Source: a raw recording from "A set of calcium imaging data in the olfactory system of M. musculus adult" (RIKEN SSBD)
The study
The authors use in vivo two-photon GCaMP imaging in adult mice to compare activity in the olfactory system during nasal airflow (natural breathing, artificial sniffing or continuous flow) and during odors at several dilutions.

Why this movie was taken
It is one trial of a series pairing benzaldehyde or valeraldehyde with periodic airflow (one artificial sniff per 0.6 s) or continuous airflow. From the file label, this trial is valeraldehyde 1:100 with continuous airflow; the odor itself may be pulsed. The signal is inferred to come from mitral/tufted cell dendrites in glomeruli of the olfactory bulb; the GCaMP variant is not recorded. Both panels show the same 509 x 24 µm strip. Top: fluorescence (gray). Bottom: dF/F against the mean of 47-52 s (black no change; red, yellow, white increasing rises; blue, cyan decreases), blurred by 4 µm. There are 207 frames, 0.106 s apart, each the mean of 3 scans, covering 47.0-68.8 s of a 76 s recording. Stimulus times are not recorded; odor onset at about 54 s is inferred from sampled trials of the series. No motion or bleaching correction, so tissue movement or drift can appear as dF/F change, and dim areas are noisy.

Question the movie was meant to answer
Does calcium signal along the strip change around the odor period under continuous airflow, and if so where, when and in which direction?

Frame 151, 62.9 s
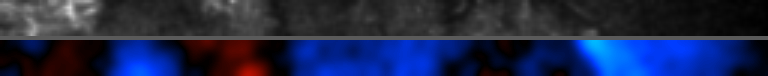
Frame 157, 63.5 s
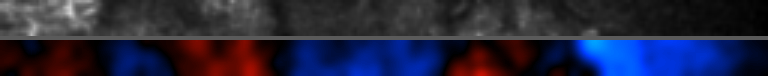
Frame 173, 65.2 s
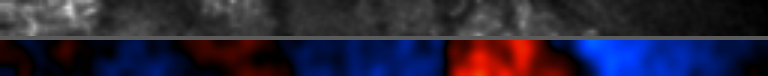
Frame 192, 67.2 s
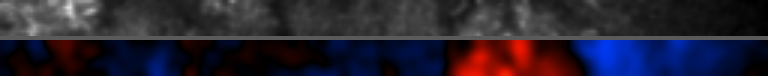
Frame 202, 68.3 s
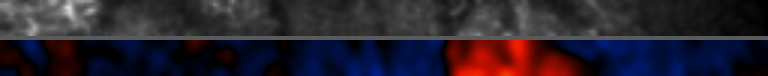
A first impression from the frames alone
The late rise grows out of an undershoot, so it is not a simple leftover of the odor response. The pair loses its excitation by about 61.2 s and is slightly low at 61.6-62.6 s. It then rises patchily from about 63.2 s, spreads toward its far flank by 65.6 s and is strongest on the central process near 66.3 s, holding to the end. Odor washing out should drive it most just after the train and then decline, whereas this rise starts below rest and builds for about 3 s. That suggests a persistent drive unmasked as slow inhibition fades, or a delayed rebound. The strongest responder would then carry an after-trace of the odor lasting seconds. It recurs in the repeat trial, according to the notes.

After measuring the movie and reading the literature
Strongest odor responder dips, then glows for seconds
In two of two trials with one odor, the bulb structures that responded most strongly dipped below their resting level after the last odor pulse and then brightened again for at least five seconds; whether leftover odor in the nose or activity inside the brain causes this was not tested.

The cause of this late rise is untested: the dataset offers no blank-odor trial, nasal odor measurement, sensory-axon recording or pharmacology, and the excerpt ends before the rise does.

What is seen concerns one strip. During ten pulses about 0.6 s apart, a pair of bright structures with a process between them responds most. After valeraldehyde, in 2 of 2 trials, the pair sinks to -12 and -8% and then stands at +18 and +21% at 5-7 s; equal stretches of baseline never left -2.4 to +2.7%. The late maps of the two trials correlate 0.99, and the rise shifts with the later train. Averaging, crop and baseline choice do not account for it; lateral movement is at most about 0.4 µm, and the late change follows the odor map better than anatomy. Focus was not measured, out-of-focus signal may deepen the dip, and one control region drifts by 2.7% in movie 29. The outward spread is mostly a display effect: the columns of the pair rise together.

Benzaldehyde narrows the claim. In 2 of 2 trials the same pair is raised late, more strongly, but without a dip. So the sequence of dip and rise was seen for one odor only, and the rise does not require a dip. Areas that valeraldehyde suppresses more deeply do not rebound above rest. Both facts weaken simple rebound.

I prefer a lasting excitation that appears as a post-odor suppression or adaptation fades, at about 60%. My fit in its favour turned out to be uninformative, because a plain exponential does as well. The reader's view that this is no leftover of the odor is only partly supported: plain washout fails, but residual odor acting on recovering sensory neurons remains open. In a different field with artificial sniffs, signal also stays raised after benzaldehyde, yet its sniff-locked swing doubles in only 6 of 14 region-trials and falls in 3, so I no longer lean toward the nose. Structures at x 290-440 keep a trace after benzaldehyde but not after their stronger valeraldehyde response, so strength of response alone does not predict it.

The nearest paper I opened, PMC4219419, reports occasional mitral off-responses and slow decays. What remains is the dip followed by a plateau in the strongest on-responder. Two papers whose titles name an odor afterimage and persistent discharge could not be read and may already cover it. The parent paper was not found. It is a real, small, repeatable effect of a known kind.

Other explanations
1. Residual odor in nose or tubing, hidden first by adaptation or inhibition (one form of the best explanation; about 35%). For: after benzaldehyde in the other field, signal stays raised and sniff-locked; late benzaldehyde maps copy the odor maps (r 0.92, 0.97). Weak points: the late sniff-locked swing at least doubles in only 6 of 14 region-trials, falls in 3 of 14, and part of any increase is expected from the raised mean. Against passive washout alone: benzaldehyde traces still climb at 7-8 s, and x 290-440 ends low after strong valeraldehyde but high (+17 to +18%) after weaker benzaldehyde responses, in 2 of 2 trials each. Affinity could explain that.
2. Bulb-intrinsic persistent activity (the other form; about 25%). For: outlasts the train by 8 s, odor- and structure-dependent. No direct test.
3. Rebound or off-response (about 18%). For: follows a dip in 2 of 2 valeraldehyde trials. Against: in those trials x 590-640 falls further (-33 to -35%) and does not rise above rest; in 2 of 2 benzaldehyde trials the rise needs no dip. An off-response without a dip is not excluded.
4. Motion or focus (about 4%). Lateral motion is measured and small; z is not measured. Bleaching cannot produce a rise.
5. Spontaneous or arousal change (about 8%). Odor-locked in 2 of 2; no blank trial.
6. Slow indicator decay: excluded as the whole cause for valeraldehyde by the trough; for benzaldehyde by the continued climb. Remainder (about 10%): mixtures or unknown.

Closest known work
Nearest paper opened: PMC4219419: mitral cells occasionally show off-responses and slow rises and decays; none in almost 1000 external tufted cell-odor pairs. Same: mitral activity after odor. Left as new: the dip followed by a seconds-long plateau in the strongest on-responder, with a different form for a second odor.
PMC3578271, opened: juxtaglomerular OFF cells with a transient calcium rise at odor offset. Differs: cell type, transient.
PMC8059884, opened: glutamate onto mitral/tufted dendrites includes prolonged increases returning slowly after odor. Fits an input-driven cause; no prior dip in the passages read.
PMC4684409, opened: persistent firing in accessory-bulb mitral cells. Different bulb.
PMC4585128, opened: peripheral habituation lasting minutes. Different time scale.
PMC5719977 and PMC5890244, opened: nothing matching in the passages read.
Probably closer but not readable: Patterson et al. 2013, PMC3761593 (not in the open collection), by title an 'odor afterimage'; Matsumoto et al. 2009 (no PMC id found, not opened), by title persistent discharge of mitral cells. Both seen in reference lists. They could already contain this.

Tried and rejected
Masking fit as evidence: rejected, since a plain exponential fits as well. 'Sniff-locked swing doubles in most raised regions' in my first draft: wrong, it is 6 of 14 region-trials; withdrawn with the peripheral lean. Spread to flank: mainly threshold, partly blur. 'The strongest responder keeps the trace' as a general rule: the pair does in 4 of 4 trials, but x 290-440 does in 2 of 2 benzaldehyde and 0 of 2 valeraldehyde trials despite the stronger valeraldehyde response. Baseline drift: rebasing changes the pair by at most 0.4 points in movies 29 and 30. Regions were first unshifted between trials; redone with 18 and 15 px offsets. Movies 27/28 as same-field controls: rejected.

